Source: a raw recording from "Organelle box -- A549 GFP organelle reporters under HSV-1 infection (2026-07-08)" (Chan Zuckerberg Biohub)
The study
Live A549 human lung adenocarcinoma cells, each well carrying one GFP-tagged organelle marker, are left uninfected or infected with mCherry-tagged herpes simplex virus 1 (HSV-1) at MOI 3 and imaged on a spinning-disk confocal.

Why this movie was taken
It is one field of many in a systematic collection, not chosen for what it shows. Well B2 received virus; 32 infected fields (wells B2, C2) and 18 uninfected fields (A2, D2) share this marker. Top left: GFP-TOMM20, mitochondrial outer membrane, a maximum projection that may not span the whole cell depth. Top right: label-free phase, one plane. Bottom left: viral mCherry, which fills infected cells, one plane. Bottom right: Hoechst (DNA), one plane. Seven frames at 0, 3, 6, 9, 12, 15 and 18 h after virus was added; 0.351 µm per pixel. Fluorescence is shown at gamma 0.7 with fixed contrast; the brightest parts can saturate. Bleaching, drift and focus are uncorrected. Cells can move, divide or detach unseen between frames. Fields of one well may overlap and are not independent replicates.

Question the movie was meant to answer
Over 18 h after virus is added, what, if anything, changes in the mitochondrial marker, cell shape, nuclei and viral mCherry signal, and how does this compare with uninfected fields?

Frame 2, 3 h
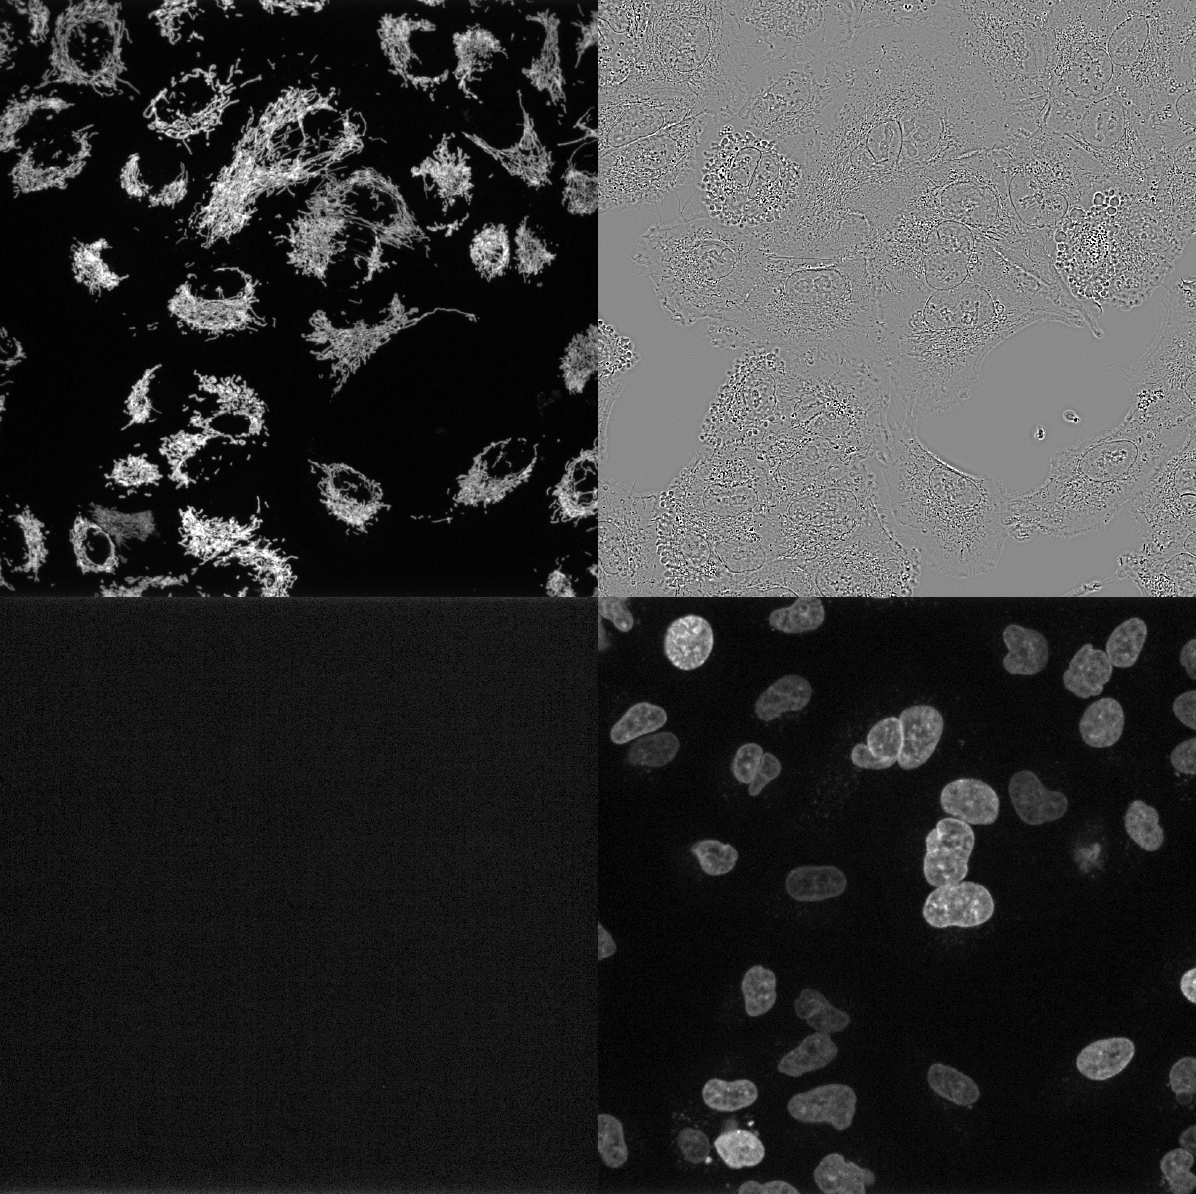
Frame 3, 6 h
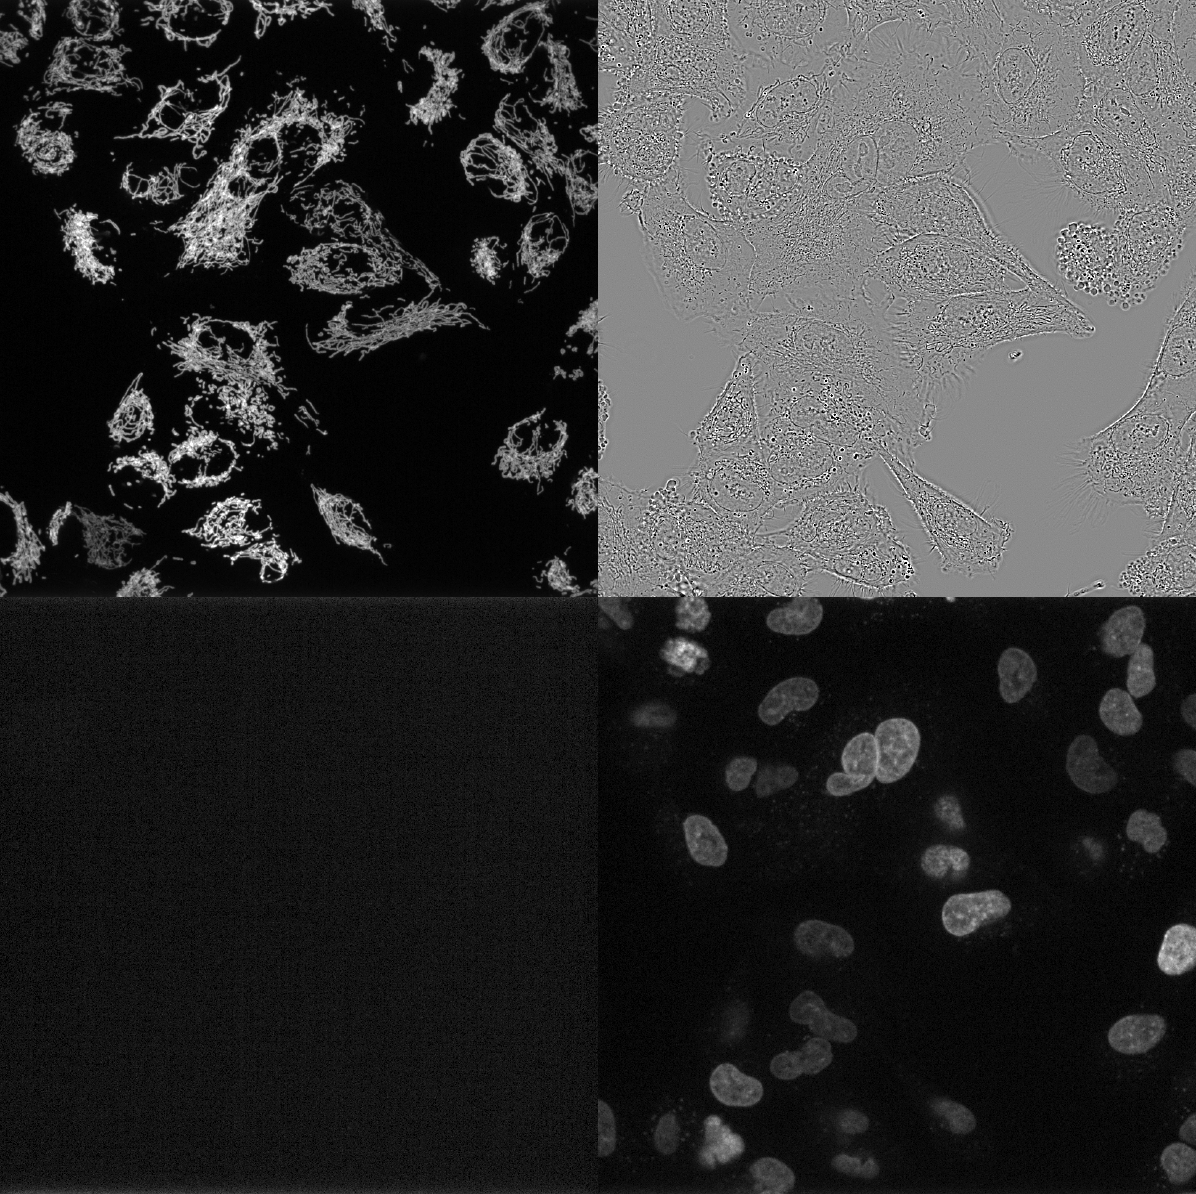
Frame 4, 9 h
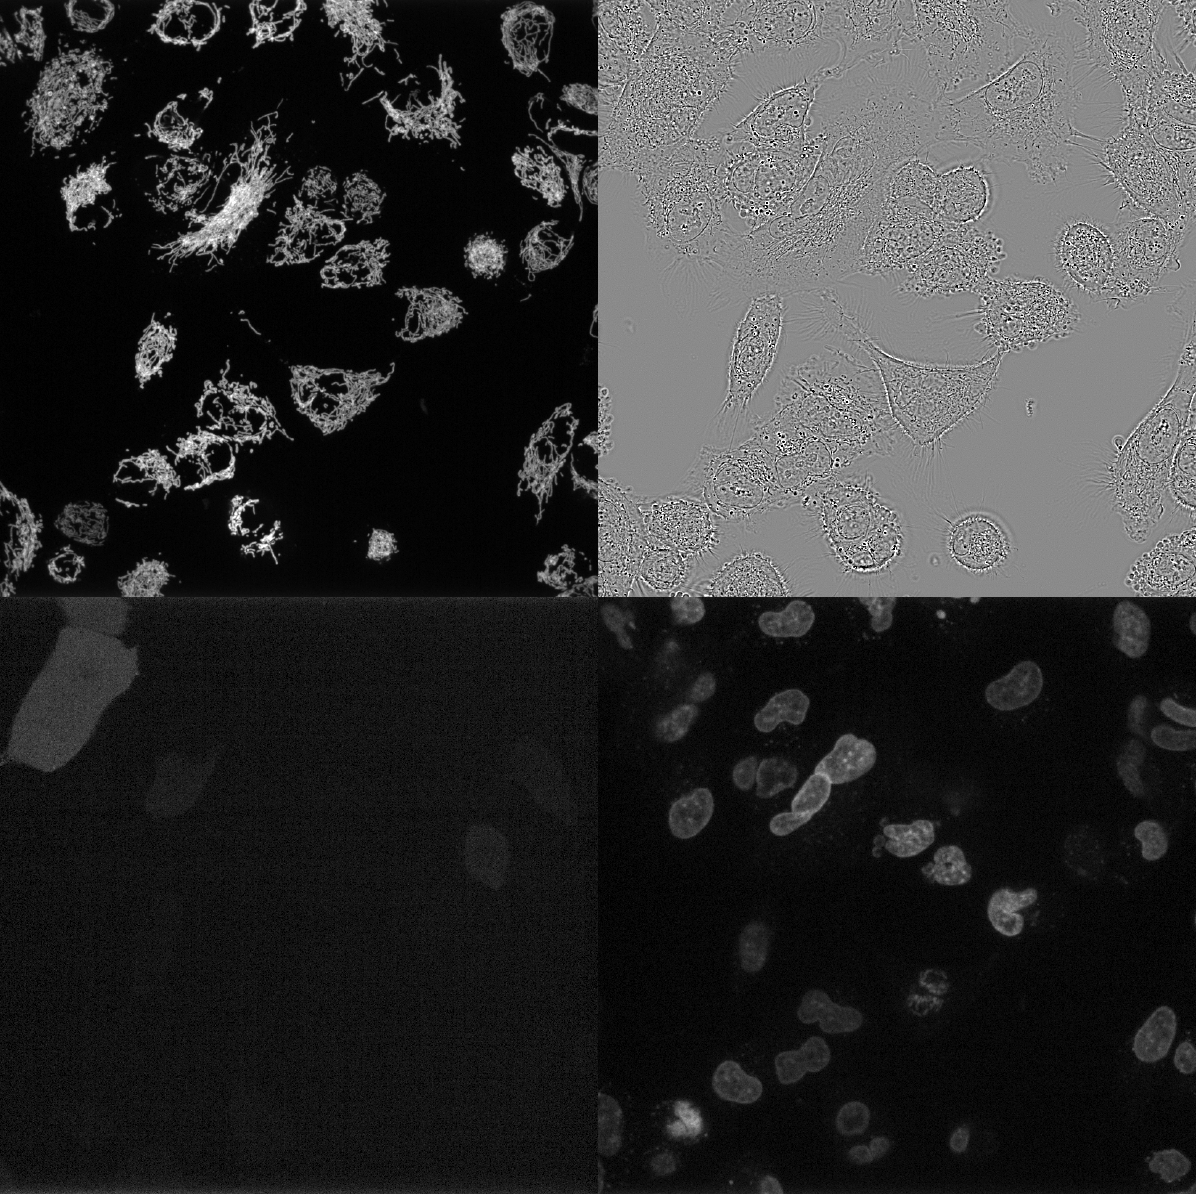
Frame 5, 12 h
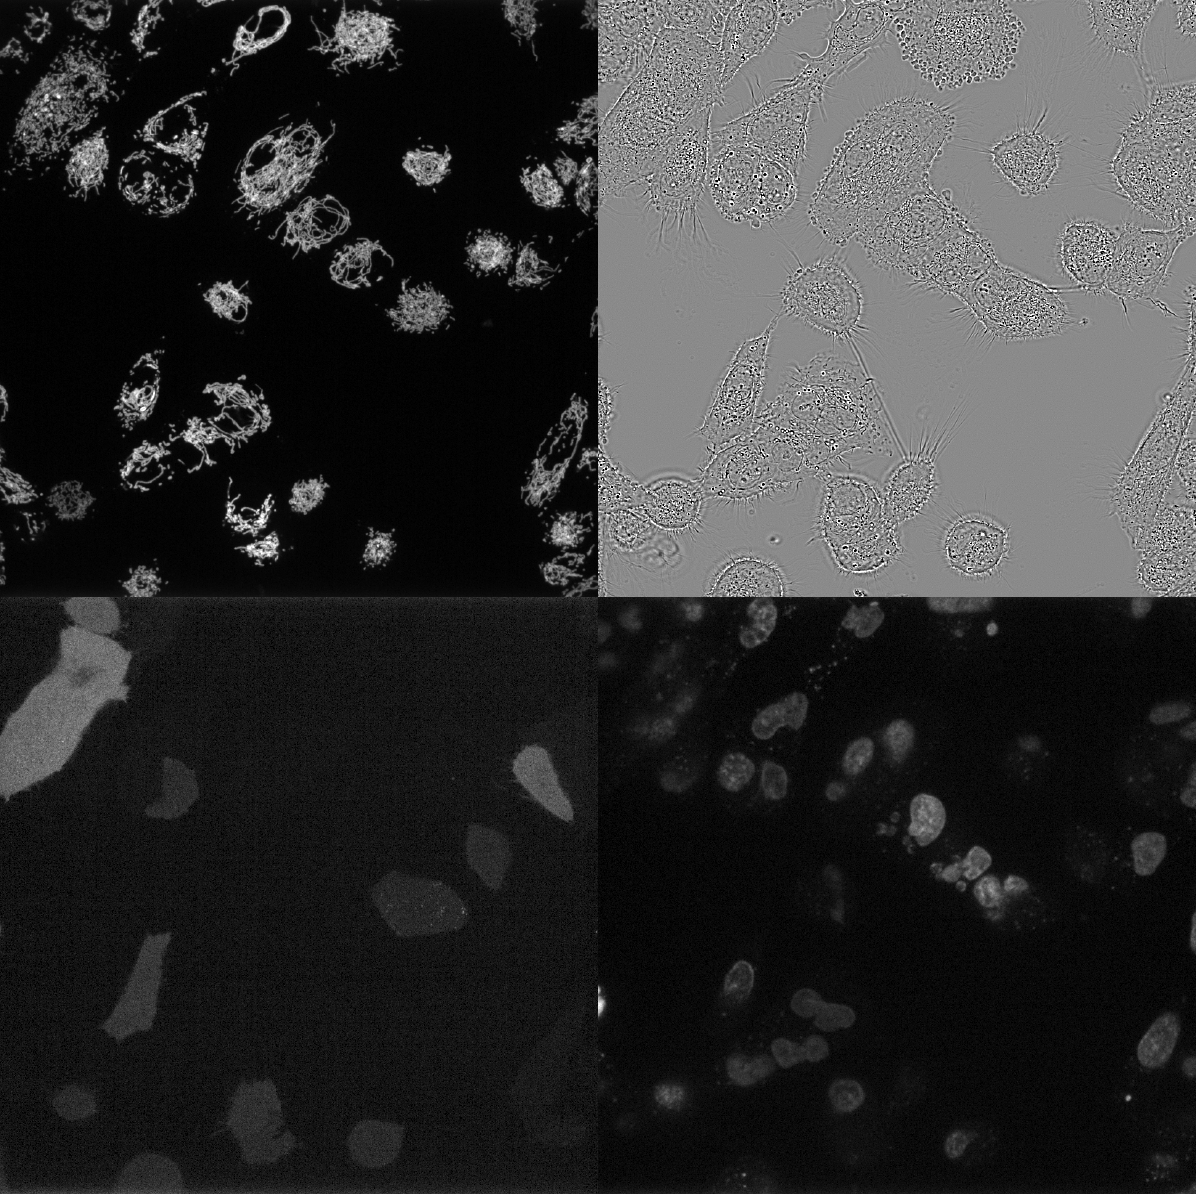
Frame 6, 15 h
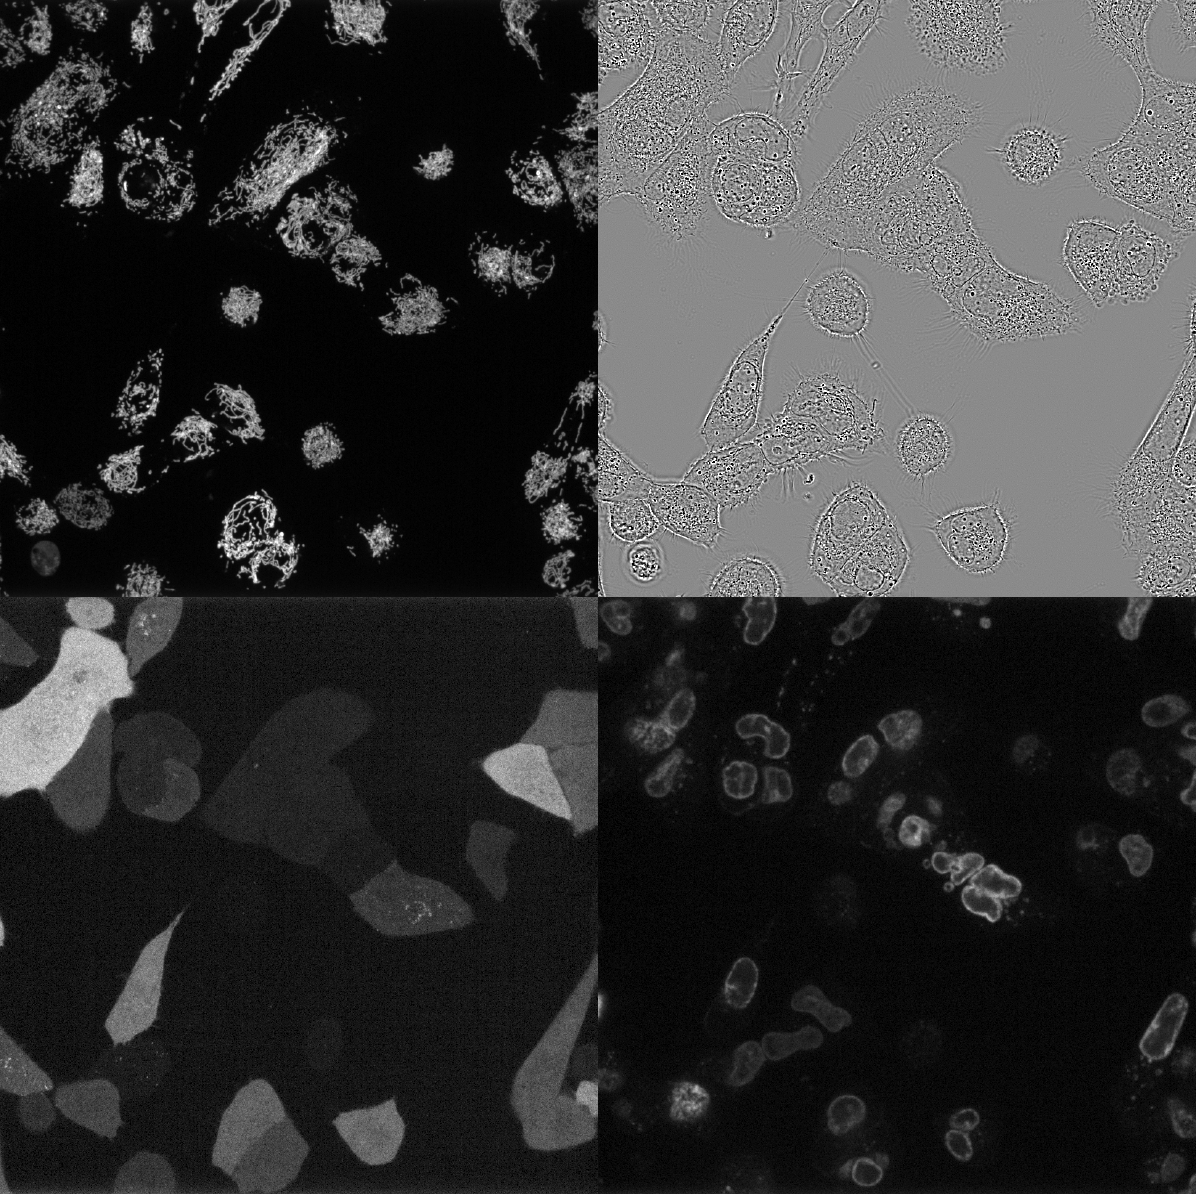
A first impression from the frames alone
Cells retract and round hours before their own reporter is detectable, while the brightest infected cell stays flat. Seen: edges narrow and leave fine fibres at 6 h, before any mCherry. Cover falls from about 77% to 64% of the field by 9 h, when only a few cells are positive, and the brightest positive cell is still spread. Uninfected fields gain cover over the same period. Some retracted cells become positive later, but others remain negative for hours. Inference: the shape change may follow early viral products, virion or tegument components, or a response to the inoculum or to factors from neighbours, rather than the late level of reporter protein. The reporter's viral promoter and kinetics are not given, so a simple detection lag remains plausible.

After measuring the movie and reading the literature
Infected cells shrink before their virus marker shows
In dishes given herpes virus, lung cells pull in their edges from about six hours, often before the virus's red marker can be detected in them, while untreated cells keep spreading; 24 of 25 such cells followed by hand turned red by 18 hours, so a marker that lags behind the infection is the simplest explanation.

What decides the cause cannot be tested here: there is no mock or inactivated inoculum, no stain for early viral protein, and no inhibitor. What can be tested is the order of events.

A549 cells in the infected wells begin to pull in between 3 and 6 h after virus is added. Cover falls from 3 to 9 h in 4 of 4 infected fields and rises in 3 of 3 uninfected fields; in the main field it goes from 87 to 76%, then 68% at 12 h. Area lost at 3-6 h is 4-6% of the field in infected wells against about 1% in controls. Cells narrow, leave retraction fibres and many become round.

The order relative to mCherry holds for a chosen sample. I followed 25 retracted cells in four fields that were still indistinguishable from uninfected background; 24 were positive by 18 h, 22 of them within two frames, and one stayed negative while clearly retracted. The original wording needs two corrections. A few cells, including the main field's later brightest, already carry faint mCherry at 6 h. And that flat bright cell is no rule: strongly positive round or compact cells are present in both C_2 fields. I also withdraw my own first impression that cells generally re-spread as they brighten: of two cells with usable areas one grew and one shrank.

The simplest reading is that these cells were already infected and mCherry is a late or insensitive clock. Reporter HSV-1 at the same MOI shows immediate-early protein at 2-3 h and all stages at once (PMC7948757). This remains inference: most cells in these wells become positive anyway, so later positivity does not prove earlier infection. The spatial test cuts both ways. At 3-6 h area lost was nearer to positive cells than expected in B_2_8, but at 9-12 h it was farther in main and C_2_5. A response of neighbours is not excluded.

Could the data handling produce this? mCherry and phase are single planes, not projections, so a cell out of plane could look negative; other round cells are detected in the same plane. Thin lamellae could fall below phase contrast, but controls go the opposite way under the same processing. Three-hour sampling makes identities uncertain and delays coarse, and the cells were selected by eye.

The nearest published work is label-free imaging of HSV-1 shape change from 8-10 h in HeLa (PMC6249643), and rounding is known to dissociate from reporter level (PMC10317221). What is left as new is the cell-by-cell order in A549, a modest addition that an early-protein stain would settle.

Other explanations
1. Response of not-yet-infected cells to neighbours or inoculum, then secondary infection (about 12%). For: one retracted cell negative to 18 h; lost area farther from positive cells than expected at 9-12 h in main and C_2_5. Against: not so at 3-6 h overall (beyond 20 um, lost vs all covered: 98 vs 92, 27 vs 52, 51 vs 60, 82 vs 76%). No inactivated-virus control, so not excluded.
2. Incoming virion or tegument effect without new viral expression (about 7%). Against: cover at 3 h is flat or higher in most infected fields; loss begins by 6 h. Not tested.
3. Abortive or slow infection (about 3% as the main cause). For: the one negative and one barely positive cell; abortive infection is reported (PMC6570482). Against: 24 of 25 became positive.
4. Mitosis, migration, focus or processing artefact (about 3%). Round mitotic cells occur in controls, and a few of the 25 could have been rounding for division or mistracked; this cannot give the net cover loss seen in infected fields only.
5. For the bright flat cell alone: large size or several nuclei. Crowded, out-of-focus Hoechst left this unresolved.

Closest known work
Nearest: PMC6249643 (opened at passages): label-free live imaging of HSV-1-GFP in HeLa, CPE from 8-10 h. Same: live shape change with reporter HSV-1. Differs: MOI 10, CMV-promoter GFP, and no cell-by-cell alignment of retraction with reporter onset in the passages read.
PMC7948757 (opened at passages): ICP0-eYFP/gC-mCherry HSV-1, MOI 3, stages mixed at every time, infection-induced rounding mentioned. Differs: organelle focus, no retraction timing in passages read.
PMC10317221 (opened at passages): VP22-null virus makes all fibroblasts GFP-positive at 20 h without rounding, so reporter and rounding are known to dissociate; the late-translation defect links CPE to late protein synthesis, which runs against a purely early trigger.
PMC10374626 (opened at passages): fixed cells; a smaller, rounder HeLa subpopulation had higher viral expression; cell size did not correlate with viral expression.
PMC5676043 and PMC6570482, opened at passages: live single-cell variability in onset and abortive infection; no retraction-before-reporter result in passages read.
Left as new: only the cell-by-cell order in A549, from 25 selected cells at 3 h sampling.

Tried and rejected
Display limit: background subtraction showed hidden positives at 6 h, so 'before any mCherry' was dropped. Cover threshold: four values agree. Distance of lost area from positive cells: mixed, both directions reported. 'Every retracted cell turns positive': rejected, 24 of 25. 'Cells re-spread as they brighten': withdrawn as a pattern, one grew and one shrank, with a bright cell rounding again. 'Brightest cells are flat': not general. Low-threshold contours were noise and were replaced by destriped images. Whole-population area against mCherry was not possible because positive cells merge. Nuclear count of the brightest cell unresolved.

